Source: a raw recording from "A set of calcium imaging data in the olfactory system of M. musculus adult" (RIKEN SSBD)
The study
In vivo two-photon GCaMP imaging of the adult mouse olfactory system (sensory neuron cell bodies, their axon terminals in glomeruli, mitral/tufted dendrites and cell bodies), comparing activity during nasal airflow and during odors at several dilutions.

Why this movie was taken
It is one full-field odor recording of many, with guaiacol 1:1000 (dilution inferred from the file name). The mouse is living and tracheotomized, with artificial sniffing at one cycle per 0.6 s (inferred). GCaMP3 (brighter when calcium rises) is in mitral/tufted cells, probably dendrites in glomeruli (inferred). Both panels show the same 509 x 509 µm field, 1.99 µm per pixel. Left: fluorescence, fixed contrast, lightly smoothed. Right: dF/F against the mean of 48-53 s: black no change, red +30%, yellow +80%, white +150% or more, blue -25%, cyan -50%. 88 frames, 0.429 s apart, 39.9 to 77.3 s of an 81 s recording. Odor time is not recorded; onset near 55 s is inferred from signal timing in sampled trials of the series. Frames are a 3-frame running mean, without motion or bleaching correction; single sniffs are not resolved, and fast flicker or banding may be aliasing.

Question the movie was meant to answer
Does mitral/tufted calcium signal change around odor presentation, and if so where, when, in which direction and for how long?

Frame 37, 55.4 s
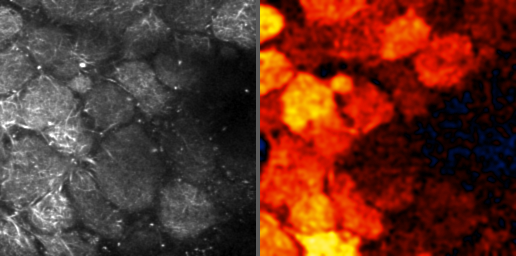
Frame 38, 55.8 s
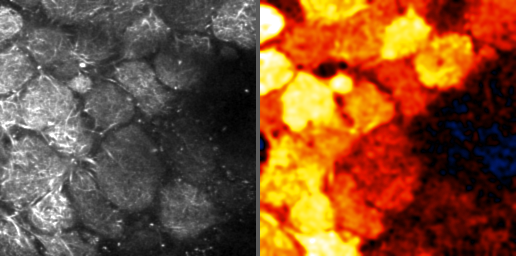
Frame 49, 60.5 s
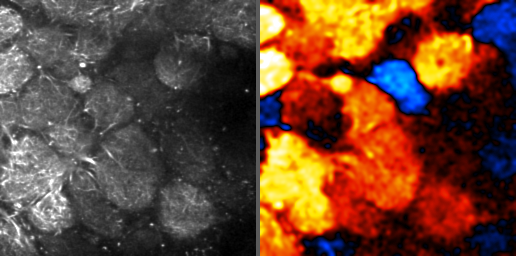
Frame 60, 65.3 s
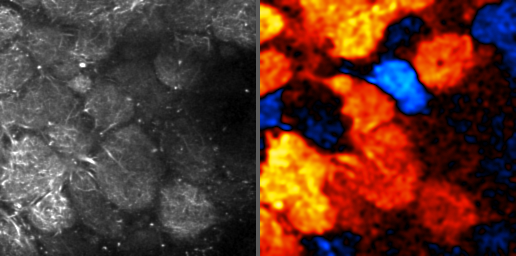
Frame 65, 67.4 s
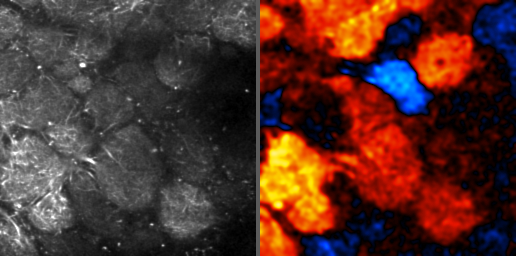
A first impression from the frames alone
Brief excitation flips to deep suppression of about 40% that shows no recovery about 10 s after the inferred odor end. Seen: the glomerulus rises weakly with its neighbours at 55.4-56.7 s, is below baseline by 58.0 s, and stays flat near -40% to 77.3 s with sharp glomerular borders beside an excited neighbour. Most other excitation drops at 67-68 s, so this suppression outlasts the likely stimulus. Inference: a large part of its resting GCaMP3 signal was ongoing activity, now silenced by lost sensory input (for example overdriven sensory neurons in block) or by long-lasting inhibition. The lack of recovery is not explained by GCaMP3 kinetics.

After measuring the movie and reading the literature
Odor leaves one glomerulus silent long after stimulus
In 3 of 3 recordings of the same spot in one mouse, a smell briefly excites one processing unit of the smell center, then its glow and its sniff-by-sniff ripple drop and stay low for at least nine seconds after the presumed end of the smell; why is untested.

Three things could not be tested: stimulus timing, a blank trial, and the sensory input to this glomerulus. The claim is therefore limited to one glomerulus, seen in 3 of 3 trials in one mouse, and its cause is open.

What is seen. In the main movie the glomerulus rises to +53% at 56.2 s, crosses baseline near 58 s and stays near -42 to -45% until 77.3 s. The other two guaiacol trials follow the same course to about -34% and -43%. The early rise survives subtraction of the surrounding ring, and 80-84% of the glomerulus's brightness above that ring is lost. Frames are registered within 0.1 pixel, the pre-odor level is stable, and the dendritic texture dims in place. The fall has a time constant near 1.2 s, far shorter than the plateau.

Sniffs are not resolved, but a 0.6-s cycle aliases to 0.66 Hz, where the pre-odor ripple peaks. Of 18 glomeruli sampled, 11 to 13 have measurable ripple. The target keeps 4-6% of it in 3 of 3 trials; only one other falls below 15%, in one trial. The target alone ends below -25%. Bottom-right keeps its ripple throughout, so sniffing continued. Injected ripple of full or half the proportional size would have been found; a quarter would not. The running mean weakens the ripple fivefold, equally before and after, and cannot create these changes. The excerpt stops before any recovery.

What it means. The resting glow was probably ongoing sniff-driven activity that was switched off (about 90%). Ripple loss alone is not specific: several glomeruli lose much of theirs in Guaiacol_1, including ones still excited. The combination with a near-constant floor is what points to silencing.

The cause is inference. Top-right is suppressed too, but this lifts at 67-68 s when excited glomeruli drop, though incompletely in Guaiacol_1. The target ignores that step. I lean to lost sensory drive with odor lingering in mucus (about 45%). The target rises earliest in two trials but only about sixth of 11 in the main movie. Lasting inhibition (about 33%) remains possible, because a glomerulus at its floor cannot report further changes.

The event is of a known kind. The nearest paper opened, PMC8059884, reports biphasic and suppressed responses and links mitral/tufted suppression to reduced glutamate, scored to 0.5 s after offset. Left as new, in passages read, is the long loss of both level and sniff ripple. The likely source paper could not be opened, and its Figure S4A-B may plot these trials.

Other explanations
1. Long-lasting inhibition within or between glomeruli: about 33%. For: sharp border, excited neighbor. Against: top-right's suppression lifts at 67-68 s and the target's does not; but top-right stays about -15% late in Guaiacol_1, and a floor could hide such dependence. In an opened paper mitral/tufted suppression persists under a GABA-B blocker, which speaks against that one route only.
2. Silent state of mitral/tufted or external tufted cells themselves: about 12%. Depolarization block of these cells with raised calcium is disfavored by low fluorescence.
3. Receptor-level inhibition by guaiacol: about 5%. It does not give the early excitation, which survives ring subtraction in 3 of 3.
4. Artefact: under 3%. See registration, in-place texture, puncta, stable pre-odor level and clipping checks. The 3-frame running mean passes only 0.196 of a 0.66 Hz ripple, but equally before and after, and cannot make a 17-s plateau or a selective ripple loss. The dF/F color panel was used only to outline the ROI. The excerpt ends at 77.3 s of 81 s, so recovery time is cut off. A focus change confined to one glomerulus is unlikely but has no reference channel.
5. Slow GCaMP3 kinetics: rejected (tau 1.2-1.3 s).
6. Odor still present to 77 s: not excluded, as times are missing; the common step at 67-68 s in 'above largest', 'largest', 'low-mid' and top-right speaks against it.

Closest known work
Nearest, opened: PMC8059884, glutamate and calcium in mouse mitral/tufted glomeruli. For glutamate, biphasic in 3.5% and purely suppressed in 7.2% of glomerulus-odor pairs; mitral/tufted suppression usually comes with glutamate below baseline, attributed to sensory adaptation, receptor inhibition or reduced external tufted drive. Same: biphasic shape and sign; double tracheotomy in its anesthetized part. Differs: odors of a few seconds, suppression scored to 0.5 s after offset. Left as new, in passages read: low level and absent sniff ripple for at least 9 s after the inferred odor end, in one glomerulus.
PMC8474650 (opened): suppressed (9/500), polarity-changing (18/500) and off-then-suppressed (2/500) output glomeruli; repeated pulses, mitral/tufted recovery time left open.
PMC8578712 (opened): suppression persists under GABA-B block, lost with glutamate receptor block; scored to 0.5 s after offset.
PMC11908152 (opened): non-monotonic and suppressed glomeruli explained by inhibition; no such after-silence in passages read.
PMC13116878 (opened): basal glomerular activity from airflow and sensory firing that odors can reduce; TTX lowers it. No such time course in passages read.
PMC7378796 (opened): sniff-locking without odor in sensory and output neurons.
PMC4585128 (abstract only): habituation after 30 s odor reflecting reduced peripheral input.
PMC3610170, PMC6175855, PMC9352350, PMC7335155 (opened): no matching case in passages read.

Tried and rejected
Lateral drift, focus change, bleaching, clipping and frozen frames (minimum frame difference >2 gray levels): not supported. Indicator decay: rejected. Global loss of sniffing after odor: rejected by bottom-right and top-right. Neuropil spill as the whole early rise: not supported, as it survives ring subtraction.
Against my reading or limiting it: target rise not earliest in the main movie; weaker plateau in Guaiacol_1; slight late upward creep; floor rises 9% with baseline; in Guaiacol_1 round, left, bottom, left edge and upper left also fall to 0.14-0.30 of pre ripple, and in Guaiacol_2 'above largest' to 0.27; 'above largest' ends -16%, and 'low-mid' -2 to -11%, below baseline, so milder undershoot occurs elsewhere; 355 and 67 pixels outside the target are below -25% in Guaiacol_2 and _3; injected ripple at 25% was not detected. The last two literature searches were refused.

